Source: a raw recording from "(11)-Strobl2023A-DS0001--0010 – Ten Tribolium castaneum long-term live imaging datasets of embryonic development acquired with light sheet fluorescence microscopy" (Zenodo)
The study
The authors film living, untreated transgenic red flour beetle (Tribolium castaneum) embryos by digitally scanned light sheet microscopy during blastoderm formation, a period of synchronous nuclear divisions. Six of the ten embryos express mRuby2-tagged alpha-tubulin only; four also express H2B-mEmerald.

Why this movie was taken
It is one recording of that reference collection, not chosen for a particular event. It shows one dechorionated embryo of the Ub alpha-tubulin-mRuby2 #2 line (homozygosity inferred from the paper). Grey is tagged alpha-tubulin (microtubules and free tubulin) under a polyubiquitin promoter; there is no nuclear marker. Each frame is a z maximum projection from one direction, so depth is lost and the far side is not shown. 41 frames, 6 min apart, 0 to 240 min; recording starts about 15-16 h after egg laying (mostly at 20 C). About 1.29 µm per pixel. The long axis is vertical; which end is anterior and which side faces the camera are unknown. The authors adjusted intensity, possibly per time point, so brightness is not quantitative. The right side is dimmer, probably from one-sided illumination. Very bright stationary surface patches are leftover autofluorescent chorion. Time stamp and scale bar are blacked out.

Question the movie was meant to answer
How does the tubulin signal change in pattern, number and arrangement across the embryo over these 4 h, and when and where do changes occur?

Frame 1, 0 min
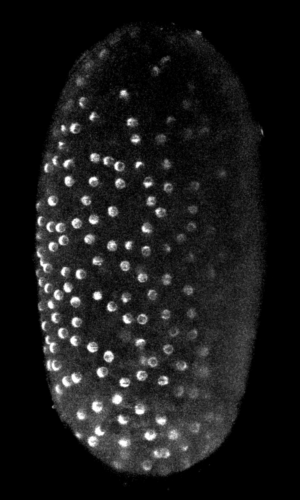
This is an early Tribolium embryo developing as a syncytium: nuclei share one yolk-rich cytoplasm, each in its own island of cytoplasm and microtubules (an energid). In this beetle, energids move from the interior to the surface and divide in near-synchrony, until membranes enclose the nuclei as cells. Tagged alpha-tubulin reports this cycle because microtubules surround the interphase nucleus and rebuild as a spindle at mitosis, while chromosomes appear only as dark gaps. The recording asks how the array changes form, and whether each division round doubles the visible units.

The embryo now looks like an early syncytial blastoderm. Well over a hundred compact tubulin bodies lie scattered near the surface, separated by wide gaps, with no sign of cell outlines. They are sparser toward the upper pole, so nuclei have probably not populated the surface evenly. Most bodies are round discs about 12 µm across, as expected of a nucleus covered by a cap of microtubules, and few are drawn out into the elongated, two-ended shape of a spindle, so most energids are probably in interphase or early prophase. Several discs carry a dark bar across the middle, which could be a chromosome plate but also a gap in the tubulin over a nucleus. Others form rings or crescents around a dark centre, which could mean tubulin gathered on one side, a tilted view, or uneven illumination. One frame cannot establish synchrony or direction; faint, blurred bodies may lie deeper.

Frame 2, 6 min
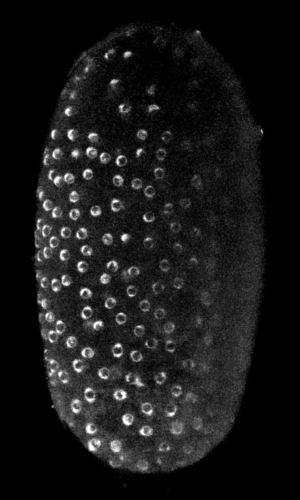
The energids have rearranged their microtubules without multiplying: most filled or crescent-shaped bodies have become rings around a dark centre, but there is no general pairing or doubling. In this projection a tubulin cap over or under the nucleus would fill the centre, so its darkness suggests that tubulin has moved to the nuclear rim and is largely excluded from an intact nucleus. Many rings are thickest on two opposite sides, as expected if paired centrosomes have separated around the nucleus in late interphase or prophase; there is no centrosome marker to confirm this.

The rings are about as large as the earlier discs and no more numerous, which supports reading the discs as nuclei covered by microtubules and their dark bars as gaps in that cover rather than chromosome plates, though some mitosis cannot be excluded. The shift is near-synchronous across the visible surface, with some filled bodies and crescents remaining. The upper pole is still sparse, and no cell outlines have appeared.

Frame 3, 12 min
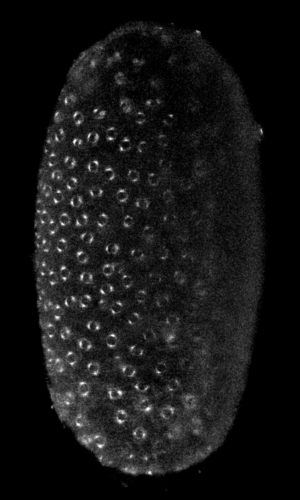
The energids have gone further towards mitosis, and most now show the bipolar arrangement expected of prophase. Each broad tubulin ring has thinned along much of its length, leaving two bright caps on opposite sides of a centre that is still dark. This contrast within single rings does not depend on overall brightness, and it strengthens the earlier reading of separated centrosomes. Microtubules are probably being lost around the nuclear rim while the two centrosomes keep or nucleate more.

A completed division is unlikely because the caps still flank one nucleus-sized space and the number of units has not doubled. The dark centre also argues against an assembled spindle. The change is near-synchronous across the well-lit surface, with axes pointing in varied directions, mostly along the surface.

The energid layer is moving toward the sparse upper pole: rings through mid-embryo have shifted together by about 13-17 µm in 6 min, and those near the lower pole probably by less, so more rings now occupy that region. The match between groups is loose, and some of the newcomers may have surfaced rather than moved along the surface.

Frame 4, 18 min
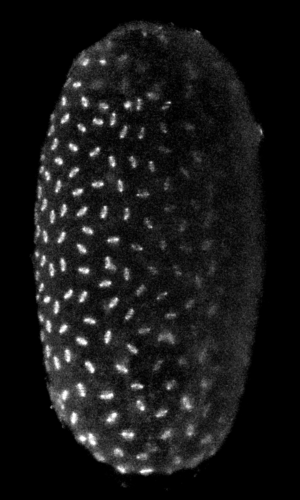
The energids have entered mitosis almost together: each hollow ring has closed into one compact, blunt rod about 16 µm long, the form expected of a newly assembled spindle. Filling of the formerly tubulin-free centre implies that the nuclear envelope has opened, at least at the poles, and that microtubules now occupy the nuclear space. In more than half of the rods the middle is still slightly dimmer than the two ends. The rods lie along the axes of the earlier caps almost without exception, supporting those as separated centrosomes that set the spindle poles. Prometaphase or metaphase is most likely, because there is still about one unit per former ring, but early anaphase cannot be excluded without a chromosome marker. A few rounder bodies are probably spindles tilted toward the viewer.

Matching neighbours and axes now lets many units be followed. Those in the upper half have shifted a further 8-19 µm toward the sparse pole, most near that pole, while those in the lower third moved little along the embryo but 5-10 µm toward the lit flank. The embryo's outline stayed put. The energid layer is therefore still spreading toward that pole, probably carried by cytoplasmic flow.

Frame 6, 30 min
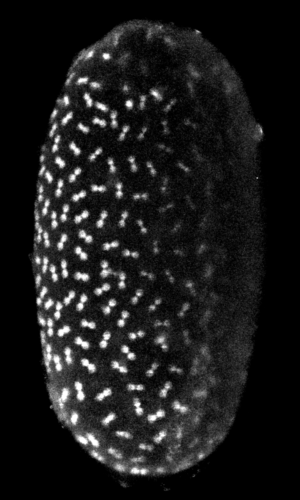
The nuclei have separated their chromosomes almost together: nearly every spindle on the well-lit surface is now a dumbbell, two rounded tubulin masses joined by a thin bridge, as expected at late anaphase to telophase. The spindles were still intact tapered rods at 24 min, so they held for at least 6 min before splitting within the next 6. Because many of these rods can be matched to dumbbells along nearly the same axis, metaphase (or earlier) now fits the 18 min rods best. The masses are probably the spindle poles with their asters, the bridge the central spindle. Each energid is yielding two units, but the pairs remain joined and no cell outlines appear between them. A few rods near the poles could lag or be seen obliquely.

The spreading I described at 18 min was not sustained: upper energids moved further toward the sparse pole until 24 min, then many moved back, and mid-embryo ones shifted away from it by about half a spindle length. Cytoplasmic flow that reverses with the division cycle would explain this.

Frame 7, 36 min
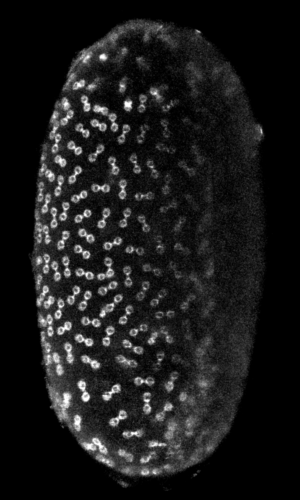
The energids have passed into telophase almost together, and their daughter nuclei are probably re-forming envelopes: each filled mass of the dumbbells is now a small ring around a dark centre. By the logic of the earlier rings, tubulin is again excluded from a nucleus-sized space. The masses at 30 min therefore probably included the daughter chromosomes, not just poles and asters. The rings are smaller than those at 6 min, as expected of newly forming nuclei. Sisters lie slightly further apart but are still joined by a thin bright bridge, probably the central spindle remnant.

One division round has thus doubled the resolvable units across the well-lit surface. Still, no outlines separate them, consistent with nuclear division without complete cytokinesis. A few compact bodies toward the upper pole could lag or be viewed end-on.

Pairs near the lower pole shifted together toward the dimmer flank by about 8-12 µm, and those just below mid-embryo moved a similar distance, partly toward the upper pole, while those in the upper third moved little. The embryo's outline held still, so local cytoplasmic flow is likelier than rotation.

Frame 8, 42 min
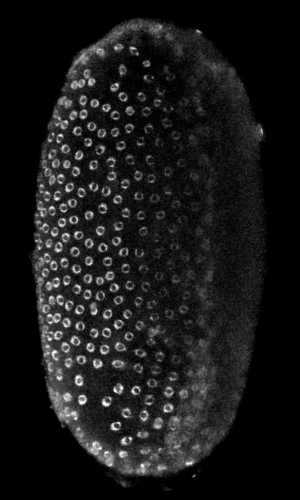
The daughter nuclei have left telophase almost together and entered early interphase. The bright bridges joining sisters at 36 min have gone across the well-lit surface, leaving single rings with wider dark centres. The nuclei have probably swelled as their envelopes sealed and they imported protein, while the central spindle microtubules disassembled. One pair toward the lower pole may still share a faint thread.

Sisters have moved apart along roughly their former axes, by about a third to a half of their previous separation where pairs can still be matched. Through mid-embryo the rings are so evenly spaced that pairs are hard to recognise. Repulsion between neighbouring microtubule asters, as proposed in other insect syncytia, could do this, but the asters are not resolved here. Ring number roughly matches the paired masses at 36 min, so there was no further division.

More distinct rings lie near the upper pole, through surfacing, movement or clearer separation of sisters. A sparse patch persists toward the lower pole, and there are still no cell outlines.

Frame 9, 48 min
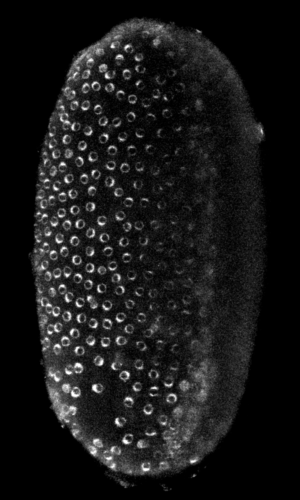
The daughter nuclei are growing through interphase, almost in step. Across the well-lit surface the rings have thinned and grown slightly, from about 7.7 to 8.4 µm across, and the tubulin-free centres have widened by roughly a sixth, as expected if nuclei are still importing protein and swelling. Many rings now carry one thick crescent, pointing in different directions even between neighbours, so uneven illumination cannot explain it. Each daughter inherits one centrosome, so the crescent is probably microtubules gathered around it, possibly already duplicated but not separated. A few rings have two opposite bright arcs and may be slightly ahead, or seen at another angle.

The energid layer has again moved toward the upper pole, by about 13 µm through mid-embryo and much of the upper half and about 9 µm a little lower, while energids near the lower pole hardly moved and the outline stayed still. This supports a cytoplasmic flow that reverses with the cycle and now brings more rings near the upper pole. Because the flow fades toward the lower pole, it leaves the sparse patch there open. Unit number has not doubled again, and no cell outlines have appeared.

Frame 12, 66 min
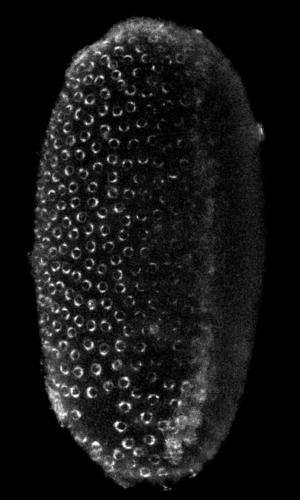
The nuclei have stayed in interphase together and are now probably preparing for the next mitosis. On many rings the single tubulin crescent has given way to two arcs, often on opposite sides. Some rings near the sparse patch kept one crescent until 60 min and show two arcs only at 66 min. This supports the 48 min idea of a duplicated centrosome whose halves then move apart around the nucleus, although other rings still carry a single crescent. The nuclei have kept swelling throughout: the rings have grown from about 8.4 to 10.3 µm across, back to the size seen at 6 min.

The arrangement resembles that at 6 min, suggesting a cycle of roughly an hour. Interphase takes most of it, whereas the rods became daughter rings within about 12 min. There is no second doubling, and no cell outlines appear.

The energid layer now parts: the upper half goes on creeping toward the upper pole, by about 10 µm, whereas energids just above the sparse patch drifted up until 54 min and then turned back, by about one ring width. The surface at the lower pole also bulged outward by about 8 µm. So the flow can reverse without a division. The sparse patch remains.

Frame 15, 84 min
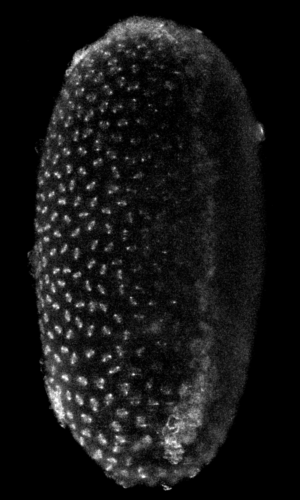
The energids have entered a second mitosis almost together: each ring has closed into one short, two-ended spindle. At 72 min most rings still had paired arcs. By 78 min these had shrunk to small caps on a faint rim while the chorion patches stayed bright, so perinuclear microtubules were probably lost before spindle assembly. Spindles then formed within 6 min. They are no longer than the former rings, and number about one per ring, so prometaphase or metaphase is likelier than anaphase. The dimmer middle in many could be chromosomes excluding tubulin. Broader bodies toward the lower pole may be slightly behind, or tilted.

The same cap-to-spindle step occurred at 12 to 18 min, making this cycle about 66 min, give or take 6.

The lower sparse patch has largely filled without division. Energids on opposite sides converged on it, mostly before 78 min, while one bordering it barely moved. Such local convergence suggests repulsion between asters or cytoplasmic flow, rather than whole-layer drift.

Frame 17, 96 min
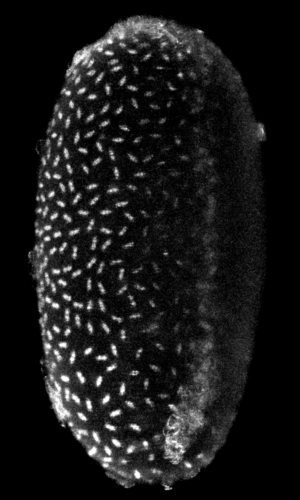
The spindles have matured almost together and are now probably at late metaphase or beginning anaphase. By 90 min the short two-ended bodies had become tapered, filled spindles across the lit surface. By 96 min many are somewhat longer, blunter rods, and several toward the lower pole are pinched or dim at the middle. The waist could be chromosomes excluding tubulin at the midplane, or the first separation of the spindle halves. No thin-bridged dumbbells have appeared and each former spindle still gives one rod, so division is not complete.

The broad lower-pole bodies at 84 min all became normal spindles by 90 min, so they were slightly behind. The dim middles at 84 min filled in by 90 min as the spindles shortened, so they were more probably nuclear space not yet invaded by microtubules than metaphase plates. The first round made the same step from 18 to 24 min, which keeps the cycle at about 66 min up to this stage. The spindles are smaller this time, about 12 µm against 15 µm at the matching stage. They are also slower to split: the 24 min spindles had split within 6 min, these have not.

Most energids shifted by less than a spindle length, so the layer is fairly steady during spindle maturation.

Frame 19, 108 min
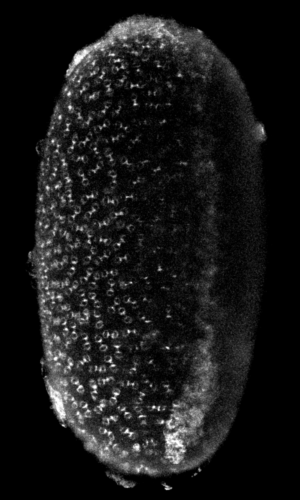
The nuclei have completed a second near-synchronous division. By 102 min nearly every rod on the lit surface had become a dumbbell with a small ring at each end, so anaphase was finished and daughter envelopes were probably re-forming around a central spindle. By 108 min the rings are wider and sisters lie further apart. Bright bridges persist between many pairs toward the upper pole but are mostly gone in the lower-middle region, which may be slightly ahead. Resolvable units have doubled again, with no cell outlines. The rods at 96 min were therefore probably close to anaphase, and the cycle again takes about 66-72 min.

As the daughters separated, energids from just above mid-embryo to the lower third streamed about 10-19 µm toward the lower pole and up to about 10 µm toward the lit flank, while those near the upper pole barely moved. Meanwhile the surface at the lower pole drew inward by roughly 10 µm, leaving chorion fragments behind; this undoes the outward bulge that had built up there since about 54 min. Flow away from the upper pole also followed the 24 min spindles. Both movements could come from cycle-linked contraction of the cortex, as in early fly embryos, where cortical contraction drives cytoplasmic flow [PMC10645513], but nothing here reports contraction.

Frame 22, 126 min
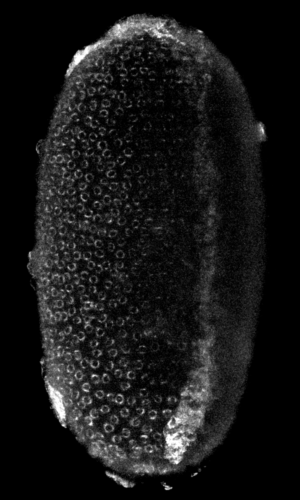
The daughter nuclei have re-entered interphase, again almost in step. By 114 min the central-spindle bridges had gone across the well-lit surface, including near the upper pole, so any lead of the lower-middle region was only minutes. The rings widened most by 114 min and more slowly afterwards, reaching about 8.4 µm at 126 min, as expected if resealed nuclei import protein and swell quickly at first. A few rings are thicker on one side or carry two arcs, but most rims are fairly even, so the strong single crescents seen 12-18 min after the first division's bridges vanished are not repeated here. The microtubules of these smaller, closer nuclei may be spread more evenly around the rim, or the centrosome may be hidden above or below it. Units have not doubled again, and no cell outlines appear.

Until 114 min energids near the upper pole were also drawn about 9 µm toward the lower pole. Then the flow reversed: by 126 min matched lower-half energids drifted about 8-12 µm toward the dimmer flank, and those from mid-embryo to the lower third also moved up to about 14 µm toward the upper pole, as after the first division. The drawn-in lower pole did not rebound, so the two movements can be uncoupled.

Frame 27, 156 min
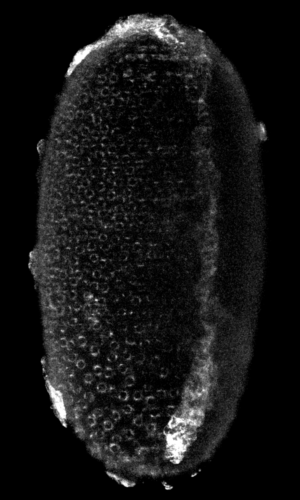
The energids remain in interphase, and this one is longer than the last: mitosis is overdue but has not begun. At the earlier 66-72 min pace, short spindles like those at 84 min should have appeared by about 150-156 min, yet the well-lit surface still carries hollow rings, with no general shift to caps, rods or dumbbells. The nuclei are meanwhile still swelling, their rings growing from about 8.4 to 10.3 µm across, nearly the size at which the previous interphase gave way to caps. Slowing cycles are typical of late syncytial divisions in other insects; in a cricket the cycle lengthens where nuclei are denser [PMC9259616]. Crowding may act in the same way here, but that is untested.

Energids at the lower pole barely moved, while many slightly above them crept about 5-13 µm toward the upper pole, leaving wider gaps. From mid-embryo upward the rings are more crowded and perhaps slightly smaller. Without intervening division figures, flow or rearrangement explains this better than a hidden round of doubling. Neither single crescents nor paired arcs dominate the rims, so centrosome separation cannot be judged; horizontal striping makes arcs on the dim flank unreliable. No cell outlines are visible.

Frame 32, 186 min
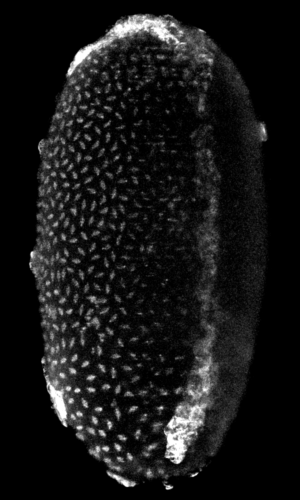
The energids have entered a third mitosis, this time visibly as a wave. The nuclei stayed ringed through 174 min, with rims fading to faint paired arcs. By 180 min energids on the well-lit flank and at the lower pole had become compact, two-ended bodies, while those further inward and toward the upper pole were still hollow rings. The rings are clearly resolved there, so dimmer light alone cannot explain the difference. By 186 min nearly all resolvable energids carry tapered, filled spindles, so the lag is only about 6 min. In other insect syncytia, spreading Cdk1 activity produces such waves; here that is a guess.

Matched to the 90 min spindles, this cycle took about 96 min against 66-72 before, confirming the slowing. There is about one spindle per former ring and no dumbbells, so metaphase or slightly earlier is likely and doubling has not occurred. Spindles remain more crowded from mid-embryo upward than near the lower pole, and the layer drifted little.

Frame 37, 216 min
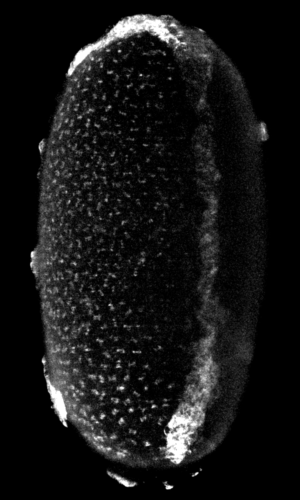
The nuclei have divided a third time but have left the division differently from before. Spindles shortened into blunter rods by 192 min. By 198 min they had split into dumbbells on the flank and toward the lower pole, while many near the upper pole stayed whole until about 204 min, so the mitotic wave persisted through anaphase.

After both earlier divisions the bridges vanished within about 12 min and daughter rings widened. Now short bright bars with flared ends, often H-shaped, remain at least 18 min after the lower half split, and few clear rings have formed. The bars are probably compacted central spindles, and the flares microtubules beside the daughter nuclei. Bright units therefore no longer count nuclei; doubling is inferred from the split spindles.

Persistent bars could be midbodies at ingrowing membranes as cellularisation begins, but slower mitotic exit is possible, and no cell outlines are visible. The lower pole again drew inward, by about 15-18 µm and mostly after the split, while from 204 min energids over most of the surface streamed about 5-12 µm toward it and toward the lit flank. The same pairing of flow and inward movement followed the second division, which supports a link to the cycle.

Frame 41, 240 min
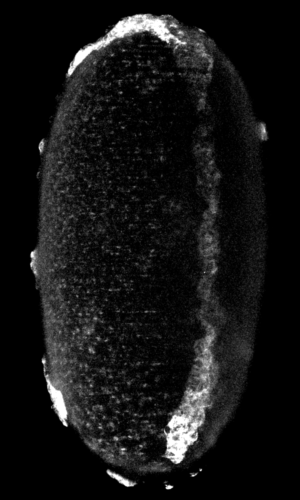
The embryo has finished dismantling the bars left by the third division, and its microtubules are now spread through a finer, more even array. Many bars and H-shapes were still recognisable at 222 min, best toward the lower pole, while others were already breaking up. They were small puncta by 228 min, and by 240 min only faint specks and short arcs remain, with a few possible small rings toward the lower pole. The bars therefore lasted about 24-30 min after the split, against roughly 12 min before, but they were not permanent. The daughters are probably in interphase, with smaller, crowded nuclei whose thin microtubule cages are barely resolved.

Such slow loss fits midbodies dissolving as membranes enclose the nuclei, but prolonged mitotic exit fits equally well. No cell outlines appear, so cellularisation remains unproven. Weak signal and striping now prevent a reliable count. No new spindles form, as expected this soon after division. The energids drift back about 6-10 µm toward the dimmer flank, as they did after the second division, and the lower pole has relaxed outward by about 10 µm, more than half of its inward movement.

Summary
The embryo develops as a syncytium: nuclei share one cytoplasm, and each is surrounded by microtubules that it rebuilds every cycle. In interphase, tubulin surrounds the nucleus as a hollow ring that keeps growing as the nucleus swells. In the interphase after the first division the rim carries first one crescent and later two arcs, probably as a duplicated centrosome separates; after the second division this is not clear. The rim then thins to two caps, a spindle forms along the axis of the caps, fills the nuclear space and splits into a dumbbell, and two small rings form and swell.

The energids went through three mitoses, probably the 10th to 12th by the paper's staging. Spindles stood at 18-24, 84-96 and 180-192 min, and split by 30, by 102 and at 198-204 min. The first two splits were nearly synchronous, whereas the third crossed the embryo with a lag of about 6 min. The interval between matching spindle stages lengthened from about 66 to 96 min, with most of the time spent in interphase, and the spindles shrank from about 15 to 12 to 9-10 µm. Meanwhile the energid layer moved back and forth, and the sparse regions filled. After the third split, bright bars persisted until about 222 min, then broke into the fine, faint array seen at 240 min. No cell outlines appeared.

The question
The movie answers this partly. Pattern is clear on the well-lit flank: rings (6, 66, 126 min) alternate with spindles (18, 90, 186 min) and dumbbells (30, 102, 198 min). Number rises in steps: resolvable units doubled by 36 and 102-108 min. The third doubling is inferred from split spindles at 198-204 min, because the later bars and specks do not count nuclei. Arrangement changes from scattered, sparse near the upper pole (0 min), to crowded and more even (126 min), though the lower pole stays more open. Change is nearly simultaneous until the third mitosis, which starts on the lit flank and lower pole (180 min). The dim flank, the far side and whether cells formed remain unresolved.

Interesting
The nuclear cycle lengthens as the mitotic wave appears. Two other embryos of the same line also slow before their third mitosis and show a clearer wave, in one from mid-embryo to the poles and in the other from the poles inward, so I am confident of both. A rising nuclear-to-cytoplasmic ratio engaging Chk1 could slow the cycle and expose small regional delays; in a cricket, cycle length rises with local nuclear density [PMC9259616]. The cause is a guess. Chk1 knockdown with a nuclear marker and faster imaging would test it.

The energid layer flows and reverses. The lower pole bulges out by about 12 µm before the second mitosis, draws in by about 15 µm after it, and draws in by a similar amount after the third before partly relaxing. Cell-cycle-timed actomyosin contraction could help spread nuclei, as cortical contraction does in early fly embryos [PMC10645513], whereas cricket nuclei hardly depend on flow [PMC9259616]; here the lower part of the layer also reversed during interphase (54-66 min). The movements are well supported; the mechanism is a guess. Imaging myosin and tracking yolk, with Rho kinase inhibition, would test it.

The bars after the third division lasted about 24-30 min, against roughly 12 min before, and similar bars linger in another embryo of the line. They may be midbodies held by ingrowing membranes, or central spindles in a slow mitotic exit. The persistence is clear, its meaning uncertain. A membrane marker with H2B would separate these, and anillin knockdown would test whether furrows are needed.

